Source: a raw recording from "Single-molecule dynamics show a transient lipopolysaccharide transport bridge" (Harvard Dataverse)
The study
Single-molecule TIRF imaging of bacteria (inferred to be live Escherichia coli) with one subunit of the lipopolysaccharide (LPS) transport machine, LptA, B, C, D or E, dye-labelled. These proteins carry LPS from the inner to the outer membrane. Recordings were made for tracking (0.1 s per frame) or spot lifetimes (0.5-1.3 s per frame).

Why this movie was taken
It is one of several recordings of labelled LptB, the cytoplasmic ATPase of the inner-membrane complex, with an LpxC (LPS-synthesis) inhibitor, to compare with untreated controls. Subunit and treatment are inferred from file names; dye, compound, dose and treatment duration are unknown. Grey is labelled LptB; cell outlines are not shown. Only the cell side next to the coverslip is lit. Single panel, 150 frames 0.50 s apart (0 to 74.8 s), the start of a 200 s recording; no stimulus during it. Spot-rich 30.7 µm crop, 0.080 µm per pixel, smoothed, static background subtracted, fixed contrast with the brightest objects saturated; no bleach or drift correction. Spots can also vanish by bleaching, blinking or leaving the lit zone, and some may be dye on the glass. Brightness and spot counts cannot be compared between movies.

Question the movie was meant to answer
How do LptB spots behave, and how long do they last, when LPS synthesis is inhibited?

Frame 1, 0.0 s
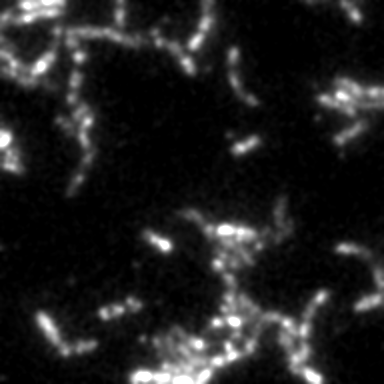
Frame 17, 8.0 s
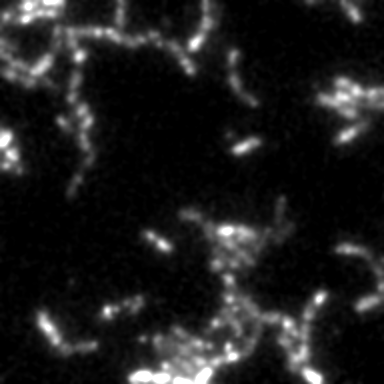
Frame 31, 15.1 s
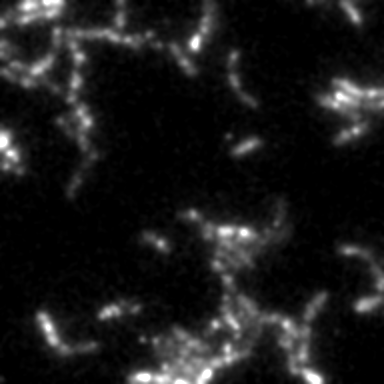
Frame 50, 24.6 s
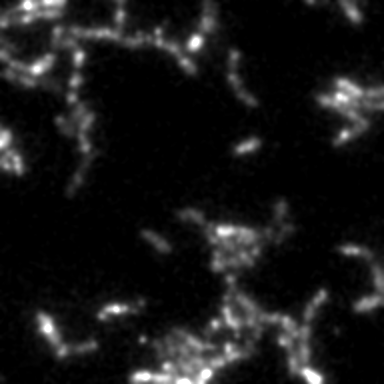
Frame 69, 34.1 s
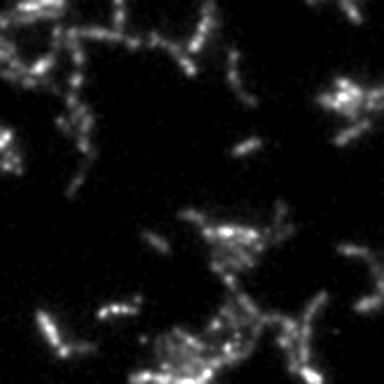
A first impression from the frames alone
One place in the lower clump lights up with LptB at least four separate times. Seen: a bright spot at 0-2 s, another at 21.1 s, the bright phase of about 5 s at 36.1-40.7 s, and the brief spot at 63.3-65.3 s all lie at nearly the same place, within about 0.2-0.25 µm by eye. The notes treated them as separate spots. The site is weak or even between bright phases (for example 8-15 s and 43.7-55 s). Inference: a lasting inner-membrane acceptor (LptFG, or LptFGC with part of a bridge) may stay put and repeatedly capture LptB for seconds. If so, the frame of the machine would outlive its ATPase occupancy even when cargo is scarce. Rivals are one dye blinking, or a place where overlapping cells or a pole make chance brightening likely.

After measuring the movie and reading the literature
Repeated LptB brightening at one spot is ordinary
A place in a bacterial clump really does light up six times with the transport protein LptB, but the glowing spots shift position while lit and many other places do the same in treated and untreated cells, so it is not evidence for one fixed docking site.

The first reader proposed that one point in a bacterial clump holds a lasting acceptor that repeatedly captures LptB. What the movie cannot show comes first: it has no LptF or LptC label, no cell outlines, no fixed-cell control and only 75 of 200 s. My test for spots arriving from elsewhere also failed: 2 of 8 linked visits begin outside the area, 0 of 13 tracks travel more than 1 µm, and brightness at the site is not related to brightness 0.6-1.2 µm away beyond chance (P 0.17-0.89). Long journeys that I saw by eye in the kymograph are therefore not established.

The brightenings themselves are real: six phases, including 4 of the reader's 4. Their average positions along the cell agree within 0.14 µm, although choosing phases by brightness at this place makes such agreement likely.

They do not behave like one stationary source. In 4 of 6 phases the spot slides by about 0.25-0.4 µm, and in 2 of 6 it jumps, as if two close spots alternate. A synthetic stationary spot added to this site's own dark frames moves far less in the same measurement: median step 0.02-0.04 against 0.06 µm, mean squared displacement about 0.002 against 0.04-0.08 µm². Three off-cell on/off spots in the other treated movies return within 40 nm.

The pattern is also common. Six or more phases occur at 13% of 102 sites in this movie and in 4 of 5 other movies; four or more occur in 5 of 5, both untreated ones included. Contrast differs between movies, so I claim nothing about the inhibitor. Starts of tracks are not clustered beyond chance (5 of 13, P 0.24 and 0.50). Simulated slow emitters can give this many visits, with assumed number and lifetime; the count alone cannot tell a visited zone from a recapturing one.

Imaging could contribute directly. A curved membrane is projected to a plane, smoothing and diffraction merge spots closer than roughly 0.25 µm (established optics), frame 1 nearly saturates, and the crop was chosen for many spots.

The best reading, about 60% and for this one site, is that several slow, confined LptB spots come and go in the same stretch of membrane, perhaps near a cell end or junction. The cause of confinement is untested. A regional or moving acceptor stays possible, a single fixed one is unlikely. The nearest paper I opened, PMC5147803, already shows confined wandering of TonB and FepA in E. coli. The source paper could not be read. Little is left as new.

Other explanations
1. Cell end, junction or overlap making spots linger or look brighter: about 45% as a contributor, overlapping with the main explanation. For: time-averaged signal is higher at 2.0-2.4 µm than at 1.4-1.8 µm, with similar zones near 1 and 3.1 µm. Untested: no outlines.
2. Two or more neighbouring spots blinking or bleaching independently, merged by the optics: about 20%. For: jumps in 2 of 6 phases; broad fits in some frames. Against: smooth slides in 4 of 6.
3. A regional or slowly moving acceptor that recaptures LptB: about 8%. For: tight phase means, 6 of 8 visits beginning inside the window, peaks at frames 1, 43 and 73 within about 1 px. Against: such sites are common and onsets not clustered. No LptF or LptC label.
4. A single fixed acceptor: about 3%; and one fixed blinking dye: about 3%. Against both: excess movement over the stationary synthetic spot. Three off-cell on/off spots with 2-3 phases return within 0.5 px or 40 nm (steps 26, 27, 64 nm; 3 of 3), against 85 nm steps here.
5. Noise or display: under 2%.

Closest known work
Nearest opened: PMC5147803 (passages), single TonB and FepA molecules in live E. coli show confined lateral diffusion, radius 0.27 µm for TonB in the inner membrane and 0.18 µm for FepA. Same: envelope proteins stay in limited regions, so repeat sightings close together are expected. Differs: other proteins, millisecond-to-second imaging. Left as new: only that one LptB example looks similar; no new principle.
PMC10842706 (source, tried, not readable): whether it analyses returns is unknown.
PMC8727689 (passages): blocking LPS synthesis causes loss of LptA and LptD; bulk blots, no LptB positions.
PMC11898776 (passages): lectin tracking of LPS export, cites single-molecule detection of Lpt bridges; no LptB recapture.
PMC12498426 (passages): in vitro LptB2FGC; LptC reassociation, not LptB exchange.
PMC11458178 (passages), PMC13742822 (short text): conformations and structures.
PMC4276291 (search entry only): FRAP/TIRF diffusion in the E. coli plasma membrane.

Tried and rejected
Stage drift, noise, and a single fixed blinking dye. Onset clustering as evidence of a special site: not significant. Long journeys through the site: suggested by eye in the kymograph, not confirmed by linking (0 of 13 over 1 µm) or by cross-correlation. Treatment effect: not testable, contrast differs. The off-cell detector also picked dim objects at 15-29 grey levels with up to 20 'episodes', which are noise; one of the three on/off controls, (311, 161), is itself dim at 33. The 'glass' nature of isolated spots is presumed. Not possible: remaining 125 s, outlines, two-colour LptF, fixed cells.

